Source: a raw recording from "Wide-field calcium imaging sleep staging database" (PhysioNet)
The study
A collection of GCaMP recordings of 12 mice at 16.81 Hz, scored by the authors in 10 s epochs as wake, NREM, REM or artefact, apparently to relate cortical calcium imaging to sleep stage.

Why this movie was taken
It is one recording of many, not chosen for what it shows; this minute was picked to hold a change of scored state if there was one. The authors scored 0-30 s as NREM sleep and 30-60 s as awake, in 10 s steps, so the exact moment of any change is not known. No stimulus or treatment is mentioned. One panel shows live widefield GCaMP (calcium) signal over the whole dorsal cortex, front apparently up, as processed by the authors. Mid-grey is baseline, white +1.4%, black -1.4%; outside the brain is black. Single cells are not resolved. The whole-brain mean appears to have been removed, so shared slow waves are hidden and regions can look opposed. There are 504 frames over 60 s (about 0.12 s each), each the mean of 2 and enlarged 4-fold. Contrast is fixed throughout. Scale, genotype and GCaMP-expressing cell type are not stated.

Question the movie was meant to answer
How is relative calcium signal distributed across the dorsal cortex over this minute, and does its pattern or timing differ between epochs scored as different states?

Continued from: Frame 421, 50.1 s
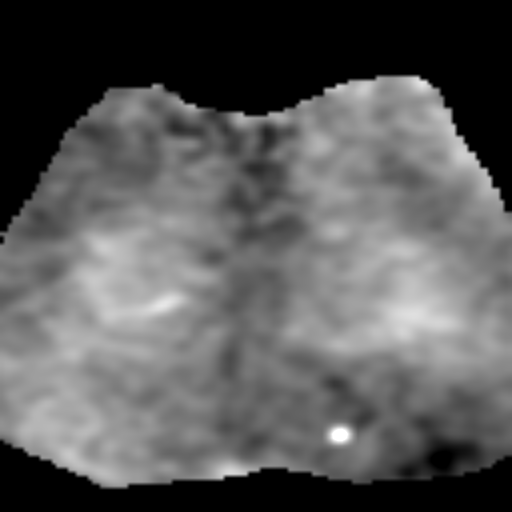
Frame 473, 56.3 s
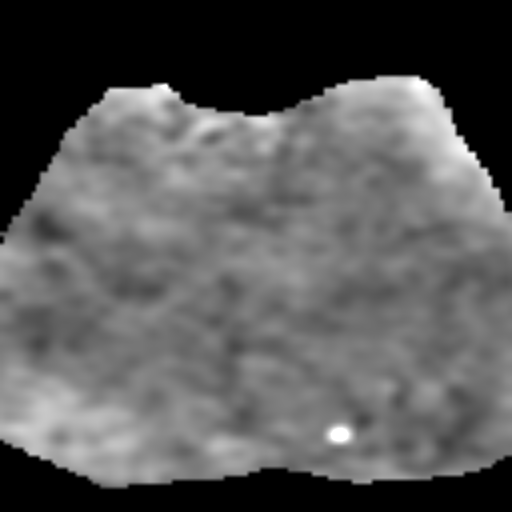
The awake-scored brain rocks once more, keeps a strong paired somatosensory-parietal excess for about a second, and is jolted mildly near 54.5 s before its map flattens. At 50.2 s the posterior margin goes dark in lobes, and by 50.5-50.6 s the midline is dark along its whole length. The paired excess is strongest then. It holds near 0.65% opposite the fixed focus until 51.1 s and decays smoothly by 52.1 s, while the other side fades sooner. That sustained plateau and gradual decay suit a calcium response to sensory feedback better than the single-step flashes before it, though the bright streak within it shows that vessels contribute.

The frontal midline is bright at 51.2-52.1 s and mostly dark from 53.2 s. At 54.5 s the posterior midline margin saturates bright; by 54.8 s the frontal midline is deeply dark, and the paired somatosensory areas rise again for about half a second. At 55.0 s the posterolateral patch, deep since about 38 s, loses nearly half its depth in one step, then clears more slowly. Release at a mechanical event suits tissue slipping back better than neurons resuming activity.

The map is now fairly flat away from the edges, which fits waking suppression of slow waves, though NREM also had flat moments. The bright lateral frontal edge remains ambiguous between motor activity and displacement.

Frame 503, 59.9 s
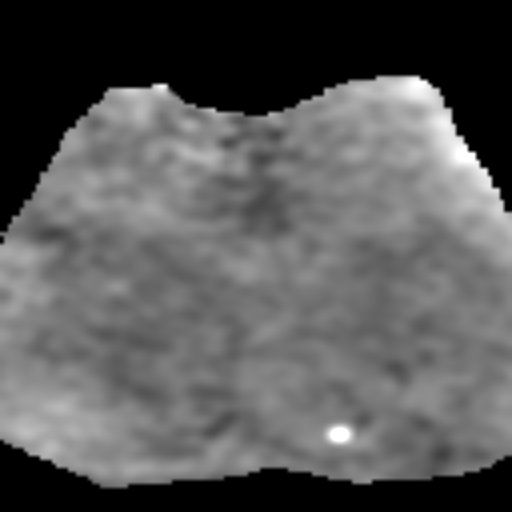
The awake-scored cortex stays quiet to the end of the minute, with only weak areal imbalance and no return of the rocking. The frontal midline is mildly dark at 56.9-58.1 s, mostly level at 58.7 s and dark again from 59.3 s, broader and softer by 59.9 s. A thin dark strip runs along the posterior midline from 56.9 to 59.3 s, then weakens. That narrow course suits sinus contrast from blood volume or small hidden global calcium rises, though the wider frontal patch could include quieter medial motor cortex.

Posterolateral cortex opposite the fixed focus stays modestly raised, fading somewhat by 59.9 s. This steadiness differs from the second-scale NREM reversals, but could be slow haemodynamics. The lateral frontal edge brightens again at 59.3-59.9 s, still ambiguous between orofacial motor activity and displacement.

Over the minute, the clearest difference between scored states away from the midline is in rapid swings shared by the two hemispheres. In probable visual cortex those at about 0.8-3.5 Hz fell from roughly 0.11% early in sleep to 0.07% late in sleep and 0.02-0.04% in waking, and frontal swings roughly halved. This fits suppression of delta-range alternation, but the decline began during NREM, the waking map was not flat at its midline or margins, and one minute cannot establish a state effect.

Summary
Cortical areas share thalamic and callosal input, which can engage both hemispheres together, while local circuits let regions differ in timing. GCaMP reports the pooled calcium signal, here only relative to the removed brain-wide mean. In scored NREM, paired parietal excesses lasted two to five seconds (2.6-4.8 and 8.7-13.3 s), and probable visual cortex pulsed about twice a second on top of them (10.1-12.0 s). Delta-range up- and down-state alternation would fit. From about 14 s the balance turned to frontal over posterior cortex, with brief somatosensory rises on both sides at 19.1 and 21.8 s. The map flipped at 28.6-29.2 s, and within half a second of the scored switch (30.4 s) the frontal midline and margin became bright and medial parietal cortex low, a change that lasted many seconds. An abrupt shift at 38.1 s left a dark posterolateral patch until about 55 s. Two bouts of rapidly reversing contrast, from 46.4 to 47.7 s and from 49.0 to 50.6 s, and a weaker jolt at 54.5 s, probably reflect brain movement with vascular contributions. The map then stayed fairly flat to 59.9 s.

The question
The movie answers this partly. Relative calcium signal was spread as weak, often bilateral areal patches, with stronger contrast along the midline and margins. Timing differed more than pattern. Rapid bilateral swings (about 0.8-3.5 Hz) in probable visual cortex fell from about 0.11% at the start of sleep to 0.07% before 30 s and 0.02-0.04% afterwards, and frontal swings roughly halved. In other mice, cortical delta power is about 300% higher in NREM than when awake (PMC7758068). The pattern also changed at the midline from 30.4 s, but that looks vascular or mechanical. The difference is not clean: the swings were already weakening in NREM and almost absent at 16-20 s, and paired rises occurred in waking (34.2 and 50.6 s). Among four other recordings, rapid posterior swings were lower in waking in two, fell only late in one and did not differ clearly in one. Mean removal hides global slow waves, and one minute cannot separate sleep state from movement or blood volume.

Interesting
1. Paired somatosensory cortex was usually raised when the frontal midline was darkest, in both states (3.0, 19.1, 29.2, 49.5, 50.6 and 54.8 s). The sagittal sinus may act as an indirect readout of a hidden global calcium rise that is largest in somatosensory cortex. Confidence is low to moderate, since paired excess also coincided with a bright midline (4.7 and 51.2 s) and some reversals took one 0.12 s step, which suits motion. Restoring the mean and comparing it with EEG and a vessel mask would test this.

2. Waking contrast reversals repeated about every 0.35-0.5 s, with a medial parietal trough of the same shape at 46.4, 49.1 and 49.6 s. The posterolateral patch appeared abruptly with one disturbance (38.1 s) and partly released with another (55.0 s). I am fairly confident of a mechanical part, but not whether limb movement, straining or forceful breathing caused it. Frame registration, haemoglobin-absorption imaging, EMG and respiration recording would separate these.

3. After the second bout, somatosensory-parietal cortex opposite the fixed focus held a plateau at 50.5-51.1 s and decayed by 52.1 s. This could be sensory feedback from movement. Confidence is low, because vessels overlap and similar rises occurred in NREM. Haemodynamic correction, alignment to many EMG-detected movements, and passive limb movement would test it.

